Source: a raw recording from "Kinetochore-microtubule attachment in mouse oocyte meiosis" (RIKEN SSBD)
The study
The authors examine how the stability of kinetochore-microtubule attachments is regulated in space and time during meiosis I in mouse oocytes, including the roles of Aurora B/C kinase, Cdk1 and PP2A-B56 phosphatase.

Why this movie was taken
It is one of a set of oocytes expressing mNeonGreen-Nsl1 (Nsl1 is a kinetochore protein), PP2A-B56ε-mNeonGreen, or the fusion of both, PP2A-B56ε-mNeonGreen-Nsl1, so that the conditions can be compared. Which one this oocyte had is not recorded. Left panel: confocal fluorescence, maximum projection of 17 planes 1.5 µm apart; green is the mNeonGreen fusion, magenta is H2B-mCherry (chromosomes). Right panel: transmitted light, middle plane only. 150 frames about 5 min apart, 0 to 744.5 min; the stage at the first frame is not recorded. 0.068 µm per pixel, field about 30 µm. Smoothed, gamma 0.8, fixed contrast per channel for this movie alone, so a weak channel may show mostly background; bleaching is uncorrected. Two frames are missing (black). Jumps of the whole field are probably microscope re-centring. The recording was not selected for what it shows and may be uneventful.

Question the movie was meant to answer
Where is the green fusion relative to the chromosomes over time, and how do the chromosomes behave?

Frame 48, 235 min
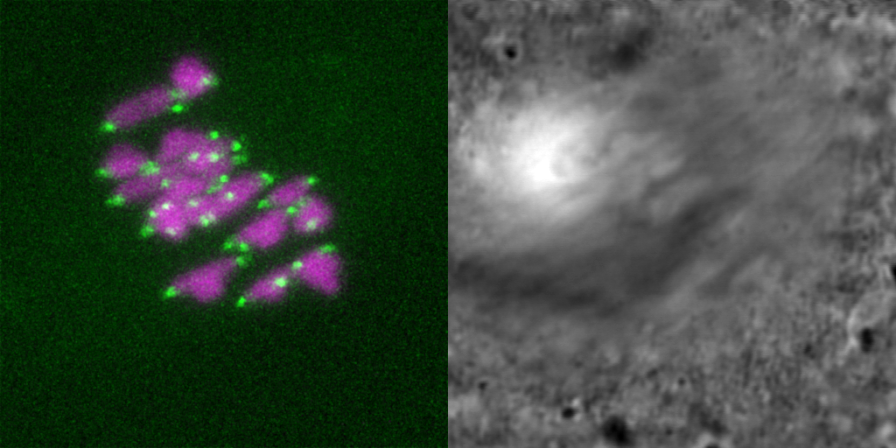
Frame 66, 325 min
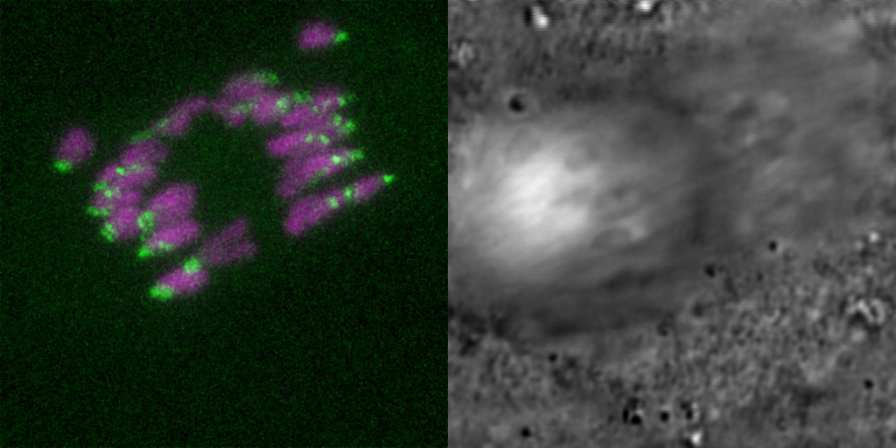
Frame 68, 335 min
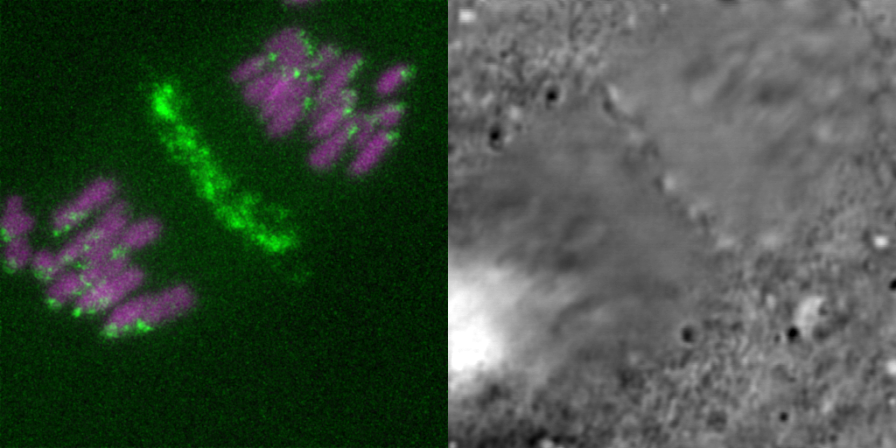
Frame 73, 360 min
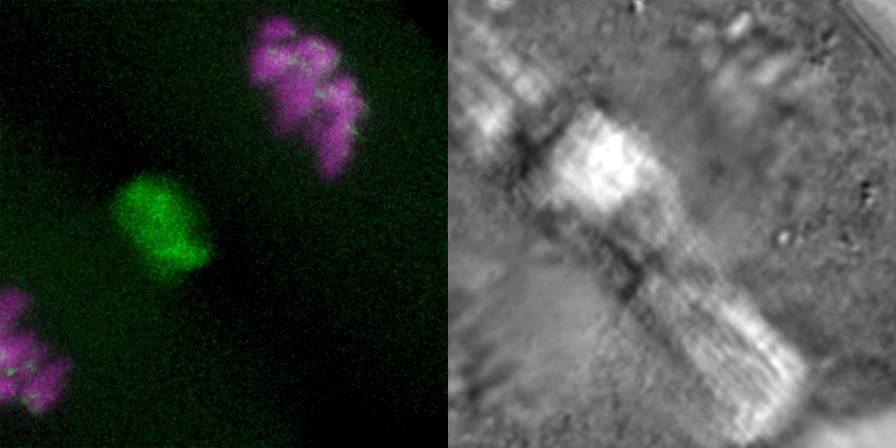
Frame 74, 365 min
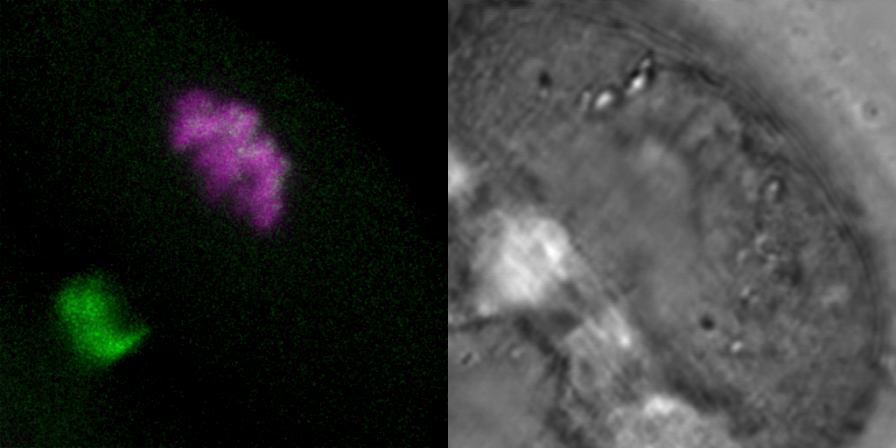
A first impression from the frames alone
Anaphase I starts with one bivalent outside the plate whose visible kinetochore foci all face one pole and lie off its chromatin. Seen: from 255 to 315 min this bivalent stays round while most others stretch. At 275-315 min its resolvable fusion foci form a short row on one side, the farthest about 1.5-2 µm beyond the H2B-mCherry edge. Ten minutes later homologues have separated, with one lone chromosome beyond each set. Known: an unstable or unattached kinetochore normally supports checkpoint signalling, although mouse oocytes tolerate some misalignment. Inference: both homologues may be attached toward one pole, with enough attachment to quiet the checkpoint, as expected if attachments are stabilised before error correction. The lone chromosomes on opposite sides argue that this bivalent may still have segregated correctly, perhaps through a hidden opposite kinetochore or late correction. Notes recorded the misalignment but not the one-sided, off-chromatin foci.

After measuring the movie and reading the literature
"One-sided" chromosome pair is probably two overlapping pairs
In one mouse egg cell, a chromosome pair that seemed to have all its attachment points on one side just before division has one on each side in every frame checked; the extra far spot probably belongs to a neighbouring pair overlapping it in the flattened image.

In meiosis I each bivalent should have one homologue's kinetochores facing each pole. The first reader saw a round bivalent beside the plate whose foci all lay on one side, beyond its chromatin, and asked whether both homologues were attached to one pole while anaphase began. The decisive test, separate z-planes, cannot be run on this projected movie, and everything below concerns one bivalent in one oocyte.

The round bivalent and the foci on its right are real. The one-sidedness is not: a lower-left focus is present in 17 of 17 frames from 240 to 320 min. Its ownership is unambiguous in one, at 245 min, when the bivalent stands clear of its neighbours with one focus right and one lower left. Afterwards a focus stays at nearly the same offset in 11 of 11 frames from 265 to 315 min.

The far focus appears at 265 min, when both ends of a stretched neighbour shift by about 3.5-4 µm the same way. Right-hand green rises from 64-96 (6 of 6 frames) to 112-188 (11 of 12), a gain close to one isolated focus (median 59, n=136), while the left side falls in 10 of 12. Chromatin lies just behind the far focus in 6 of the 8 frames where that can be tested, continuous with a faint strand from the neighbour. I infer that the neighbour slid behind the round bivalent and that the far focus is its kinetochore. The maximum projection itself could therefore have produced the finding.

Several measurements do not fit neatly. Total green is not conserved; left values are high at frames 60 and 63; no strand excess is seen at frames 57 and 62; only one right-hand peak shows at frame 55. Isolated foci may be single sisters, so split sister kinetochores of one homologue remain possible.

At 325 min two lone chromosomes of near-equal H2B (244 and 250) lie on a line at 24.7°, within the 20-33° range of the bivalent's own axis, their midpoint close to where it had been, each led by its focus. This fits 1:1 segregation of a bi-oriented bivalent. Microtubules, tension and checkpoint state were not imaged, so the attachment itself is untested.

None of 3 other movies shows a one-sided bivalent before anaphase by eye; one shows a compact peripheral bivalent with a focus on each side. The nearest paper opened, PMC3898714, already states that oocytes tolerate rare misaligned bivalents, and this movie adds nothing to that. The source paper could not be opened; its abstract does not mention the case.

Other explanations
Both homologues attached to one pole (about 6%). For: roughly double green on the right from 265 min, which this also predicts. Against: an opposite focus in 17 of 17 frames, equal lone chromosomes on opposite sides at 325 min, and chromatin leading to the far focus in 6 of 8 testable frames.

Sister kinetochores of one homologue split apart in a bi-oriented bivalent (about 10%). For: isolated foci may be single sisters, so a rise of one focus does not by itself exclude this; segregation is also normal. Against: splitting alone should not raise right-hand green from 64-96 to 112-188, and the rise coincides with the neighbour's shift. Progressive recruitment of the fusion could add green, but the step falls at one frame.

One side unattached, corrected just before anaphase (about 2%). Against: left-right axis at 20-33° in 16 of 16 frames over 75 min. Checkpoint state untested.

Whole-field jumps do not explain it: offsets are relative to the bivalent.

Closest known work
Nearest opened: PMC3898714 (passages on misaligned bivalents). It states that meiosis I is little affected by rare achiasmatic or misaligned bivalents and that the oocyte checkpoint response to a few is weak. Same: anaphase with a displaced bivalent. Differs: cohesin/chiasma genetics, and the bivalent here is probably bi-oriented, so it does not test that rule. Nothing is left as new.
PMC3220673 (opened, passages): a single bivalent can keep the checkpoint active in oocyte halves; discusses Nagaoka 2011 on a critical mass of attached chromosomes.
PMC7072534 (opened, passages): review; attachment stabilisation by PP2A-B56 is timed and independent of tension.
PMC7363986 (opened, passages): attachment errors in vitrified oocytes.
PMC2765619 and PMC5058671 (not opened, search abstracts only): Bub3, and misaligned chromosomes and aneuploidy after Zfp207 depletion.

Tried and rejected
My first draft said about one whole homologue's kinetochore signal moved from left to right. Fixed-window means gave only a rise of about 43 on the right and a fall of about 16 on the left, so I re-measured with masks around each focus and now claim only that the right side gained about one focus. Body-to-plate distance along the spindle gave 0.9-6.3 µm depending on the reference kinetochores, so no misalignment distance is claimed. The automatic left-right pairing failed at frame 65; a check finds left foci there. Transmitted-light registration between frames 65 and 66 suggested a shift of about 10 px, so the match of midpoints is only good to about that. The other movies were checked by eye; green is weak in 150118 L2, and 150227 L15 is sampled every 15 min, so absence there is weak evidence.

